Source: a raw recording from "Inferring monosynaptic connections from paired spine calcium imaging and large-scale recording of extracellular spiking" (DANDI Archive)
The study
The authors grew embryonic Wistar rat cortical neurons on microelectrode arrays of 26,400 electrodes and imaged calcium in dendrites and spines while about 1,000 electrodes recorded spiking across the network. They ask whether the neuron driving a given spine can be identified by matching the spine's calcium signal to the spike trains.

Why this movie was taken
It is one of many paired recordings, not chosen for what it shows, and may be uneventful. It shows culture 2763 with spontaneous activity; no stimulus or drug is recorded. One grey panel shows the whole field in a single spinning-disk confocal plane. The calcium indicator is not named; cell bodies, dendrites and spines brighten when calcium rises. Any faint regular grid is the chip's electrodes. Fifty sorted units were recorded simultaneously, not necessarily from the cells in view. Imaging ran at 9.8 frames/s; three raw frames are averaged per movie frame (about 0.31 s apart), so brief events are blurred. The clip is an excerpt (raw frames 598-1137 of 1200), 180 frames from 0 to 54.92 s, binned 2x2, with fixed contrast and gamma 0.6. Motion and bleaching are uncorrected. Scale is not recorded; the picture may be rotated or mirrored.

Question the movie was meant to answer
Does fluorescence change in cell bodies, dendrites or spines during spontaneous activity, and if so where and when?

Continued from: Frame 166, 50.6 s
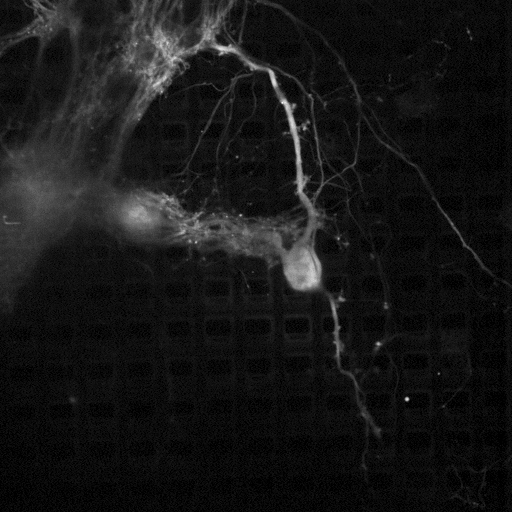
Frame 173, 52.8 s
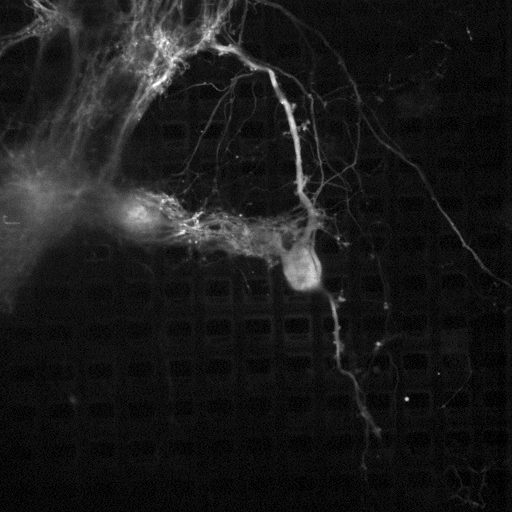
Two small events with different members break the quiet. At 51.2 s, as the electrodes peak, calcium rises by 15-20% in the main neuron's soma, thick dendrite and descending dendrite together, with fainter changes in the tangle and cell mass. The second soma shows nothing. The shared rise across the main neuron fits one or a few spikes travelling back into its dendrites and opening voltage-gated calcium channels, so this cell can fire in an event that leaves its neighbour out. It is fading by 51.5 s and gone by 51.9 s.

By 52.8 s, 6.8 s after the last broad burst, another group fires. Calcium rises in the short processes beside the second soma, the thin side branch, a tangle fibre, the strand and the cell mass, where fine radiating processes stand out. The second soma gains about a third and is still rising, while the main neuron shows only a trace. This resembles the earlier events led by the clump and supports a recurring subgroup. Transmitter supply and excitability have recovered enough for local firing, but whether it spreads is open: the 44.8 s event preceded a broad burst, while the 35.6 s flare faded. No spine brightens alone.

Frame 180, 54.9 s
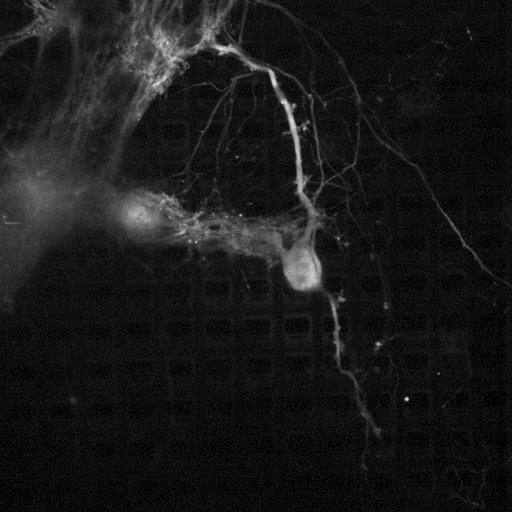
The subgroup's firing builds for one more step, recruits the second neuron strongly, then dies out in this field without a broad burst. By 53.1 s calcium doubles in the second soma, so its modest rise at 52.8 s was probably only the onset. The short processes beside it, the tapering process that follows this neuron, the strand and the cell mass brighten too. The local groups can therefore fire together, as in the 44.8 s event, rather than only taking turns. The main neuron gains at most about a tenth.

Fine neurites lose much of their signal by 53.4 s, and the second soma falls quickly at first, then slowly. At 54.4 s the electrodes record a population peak nearly as large as the one during the 46.0 s burst, yet here it leaves only a brief pause in the decline of the cell mass and second soma. Spiking by many neurons elsewhere thus does not guarantee recruitment of these cells, which probably depends on which neurons fire and how they connect. At 54.9 s, 8.9 s after the last broad burst in view, the main neuron lies near its resting level. Spines beside its thick dendrite stay close to rest, with no isolated synaptic signal resolved.

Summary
These cortical neurons form a spontaneously active network whose events recruit the imaged cells to very different degrees. Wide rises occurred at 5.8, 6.7-7.1, 14.7, 17.5, 20.6, 24.2, 32.2, 40.8 and 46.0 s. From 17.5 s on, the six full-size bursts drove both somata, both dendrites of the main neuron, the tangle, the cell mass and the long axon-like process together; the descending dendrite rose to about three to four times rest. Recurrent excitation probably synchronised these cells, with spikes opening voltage-gated calcium channels.

Smaller events differed in membership. The main neuron joined those at 22.1, 29.1, 35.6 and 37.7 s, by about a quarter to a half, and one at 51.2 s weakly. It was nearly silent at 2.1, 11.7 and 39.0 s and weak at 9.8, 44.8 and 52.8-53.1 s, when the second neuron or clump fired. Fine neurites lost much of their calcium within a step or two; both somata cleared over about a second to several seconds, probably through pumps and exchangers.

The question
Fluorescence clearly changes in cell bodies and dendrites during spontaneous activity, and nearly every calcium event falls close to a population peak on the electrodes. The reverse fails: large peaks at 4.3 and 54.4 s have little or no counterpart here, so this field samples only part of the network.

Spines mostly brighten with their dendrite, and saturation hides them in large bursts. Two candidate local signals appear while the main neuron is otherwise quiet: protrusions on the descending dendrite rise by about a fifth to a quarter at 11.7 and 39.0 s, over two steps, with the adjoining shaft flat. Synaptic calcium is possible, but crossing neurites are not excluded. Without per-unit spike trains, no spine can be assigned to a presynaptic neuron.

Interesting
First, the smaller events separate at least three groups. The tapering process follows the second soma almost perfectly; the short processes, the side branch and a thin process beside the main soma follow each other; the main neuron follows neither. Another recording of this same field also shows strong second-neuron events with little main-neuron response. Confidence is high for the separation and low for the wiring; stimulating single units while imaging would test it.

Second, the local rises on the descending dendrite coincide with firing of the second neuron or the clump group. They could be synapses from those cells. Confidence is low; matching the full-rate traces to single-unit spikes, then blocking NMDA receptors, would test it.

Third, full-size bursts came about 3 s apart from 14.7 to 24.2 s, then 5-9 s apart, with none in the last 8.9 s although the electrodes kept recording peaks. In excitatory cultures and models, short-term synaptic depression together with slower cellular adaptation can space network bursts irregularly [PMC3795681]. Shifting recruitment of these particular cells is an equally good reading, and chance is possible. Longer paired recordings, and evoked bursts at set delays, would separate these.

